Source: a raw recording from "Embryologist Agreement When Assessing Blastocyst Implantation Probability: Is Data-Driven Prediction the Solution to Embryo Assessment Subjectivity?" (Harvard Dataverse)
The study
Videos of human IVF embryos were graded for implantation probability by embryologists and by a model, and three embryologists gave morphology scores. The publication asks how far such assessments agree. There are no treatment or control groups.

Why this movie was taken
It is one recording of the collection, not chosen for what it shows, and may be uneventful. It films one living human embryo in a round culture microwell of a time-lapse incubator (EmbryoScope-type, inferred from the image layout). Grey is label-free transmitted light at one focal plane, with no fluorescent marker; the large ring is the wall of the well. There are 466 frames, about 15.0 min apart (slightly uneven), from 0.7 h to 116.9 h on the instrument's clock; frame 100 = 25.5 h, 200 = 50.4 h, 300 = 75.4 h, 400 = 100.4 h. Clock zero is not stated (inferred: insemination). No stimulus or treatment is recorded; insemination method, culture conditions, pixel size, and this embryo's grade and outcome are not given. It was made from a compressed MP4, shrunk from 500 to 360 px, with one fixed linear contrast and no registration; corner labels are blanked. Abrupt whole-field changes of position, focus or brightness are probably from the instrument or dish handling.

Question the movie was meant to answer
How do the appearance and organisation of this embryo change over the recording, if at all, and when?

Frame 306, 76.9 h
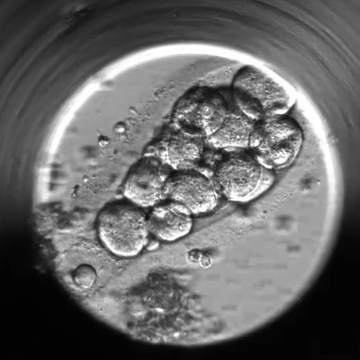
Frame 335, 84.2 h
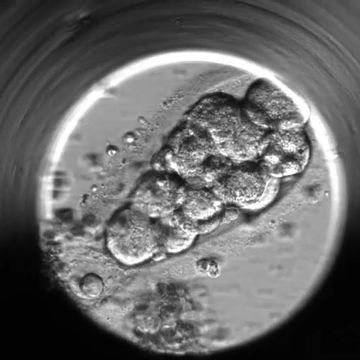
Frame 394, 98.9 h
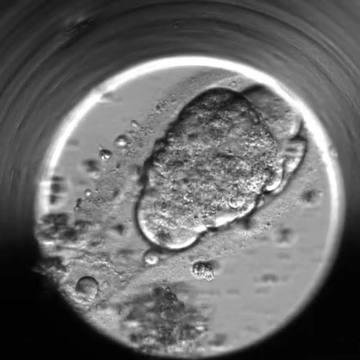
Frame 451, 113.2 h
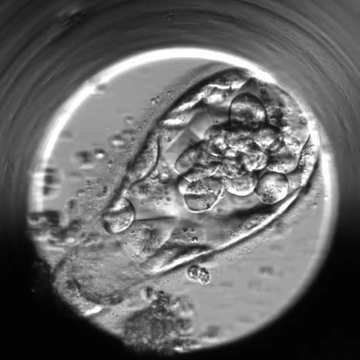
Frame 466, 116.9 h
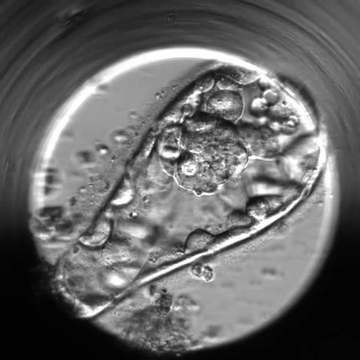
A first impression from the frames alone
Inner cells decompact into separate glassy spheres during cavitation, then recompact into one clump. Seen: the morula is nearly seamless at 98.9 h, individual rounded cells stand out at 106.9 h, strongly refractile separate spheres fill the interior at 110.2-113.4 h, and a single clump with a shared contour is present at 116.9 h. Known: a human inner cell mass may be loose or tight, but usually only its end appearance is scored. Inference: adhesion or surface tension may be lost and regained, perhaps with fluid passing between the cells or with lineage sorting. Synchronous mitotic rounding or damaged cells are alternatives.

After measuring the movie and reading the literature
Loose inner cells pull back into one clump
In one of four human embryos viewed, the tightly joined inner cells came apart into rounded, grape-like cells for about nine hours as fluid filled the embryo, and then drew together into one clump in the last two hours of the film.

First, what does not support the finding. The full sequence appears in 1 of 4 embryos opened and clearly repeats in 0 of 3 others. The final clump does not regain the smoothness of the morula. No test of cause could be run, and the order of events in other embryos goes partly against the fluid explanation.

A human embryo first becomes a sealed ball, then pumps in fluid to make a blastocyst with a small inner cell group. That group is usually graded tight or loose once, at the end. Here the inner mass is almost seamless at 96.9-101 h. A cavity opens at upper right at frames 404-411; outlines appear from 414, and by 424-430 (about 106.4-107.9 h) the interior is full of round, refractile, mostly touching cells. They remain so to 459. The wall partly collapses at 453-454 and re-expands. Outlines merge over 460-464, leaving a clump at 465-466.

Cell-scale contrast rises from 8-12% to 19-27% and falls to 14-16%. Loose exceeds both morula and clump in 60 of 60 region placements, but the clump also stays above the morula in 60 of 60. Outlines smooth from solidity 0.91 to 0.97-0.98, in one unblinded tracing.

Could the images have made it? There is one focal plane, with no projection or averaging. Debris stays equally sharp and frames are not repeated, so focus jumps, splicing and choice of excerpt are unlikely. Cells leaving the plane could exaggerate the end: traced area shrinks and the group turns.

Other embryos differ. UXSC separates before an obvious cavity and stays loose. DYUM rounds into a clump but its cells were never clearly separate. THWI stays cohesive through cavitation and turns lobed later.

I favour, at about 50%, fluid prying contacts open and the cells re-adhering once it collects, as microlumens do in mouse. Late ordinary decompaction and re-compaction, seen in 168 of 281 human morulae (PMC9883889), is the main rival and may be the same process. Nearly nine hours of rounding argues strongly against synchronous mitosis, under an hour in human trophectoderm. Wholesale death fits poorly with re-clumping, but viability is untested. The first reader's loss and regain of adhesion or tension is unmeasured.

The record does not mention it; the paper was unavailable. What is left as new is one embryo whose inner cells loosened and partly re-clumped inside the blastocyst: a new case of a known kind, worth counting in the rest of the deposit.

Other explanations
(a) Ordinary decompaction and re-compaction running later than usual, linked to division and rearrangement: about 30%. For: 59.8% of human morulae do this (PMC9883889); UXSC loosens before cavitation. Against: here the loosening cells lie inside an expanding wall. Overlaps with the lead.
(b) Clumping driven by the partial collapse at 453-454: about 10%. For: contrast starts falling after 456 and outlines merge about 1.5 h later. Against: cells still round at 457-459; THWI is more lobed after its collapse.
(c) Different cells brought into one plane, or a clump out of plane before: about 8%. For: single plane, the group turns and its area shrinks at 461-466. Against: steady debris sharpness and visible continuity at 15 min steps. No z-stack, so not excluded.
(d) Synchronous mitotic rounding: below 2%; rounding lasts about 8.7 h, mitosis in human trophectoderm about 51-53 min (PMC7618924; inner cells not measured).
(e) Dying inner cells as the main cause: below 5%; untested by any viability stain. Vesicles at upper right may be fragments.
(f) Epiblast/hypoblast sorting: below 5%; in fixed embryos these separate between late day 6 and day 7 (PMC10233721).

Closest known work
Nearest, opened (passages): PMC9883889: decompaction then re-compaction in 168 of 281 human morulae by time-lapse. Same: reversible loosening in human embryos. Differs: morula stage and whole blastomeres. Left as new: one embryo in which inner cells do this inside an expanding blastocyst wall.
Opened (passages): PMC10656516: lipid vesicles, reviewing mouse microlumens; same candidate mechanism, no human embryos. PMC7618924: human blastocyst live imaging, mitotic times, growth/collapse cycles; passages read do not describe inner-cell loosening. PMC13059644: inner-cell-mass fragmentation and collapse in 1,182 embryos, scored as present/absent. PMC9366165: closely or loosely packed grades at end point. PMC10233721: timing of lineage separation in fixed embryos.
Not opened (listing only): PMC10546075, PMC6993169, collapse and outcome.

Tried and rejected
My first reading that DYUM repeats the full sequence: withdrawn after a finer look. Contrast as a general compaction score: steady under 60 placements here but fails in DYUM. First debris box was misplaced, replaced by tracked debris. Cell segmentation and contact length not attempted: overlapping cells in one plane. Ten searches found no report of inner cells loosening and re-clumping in a human blastocyst.

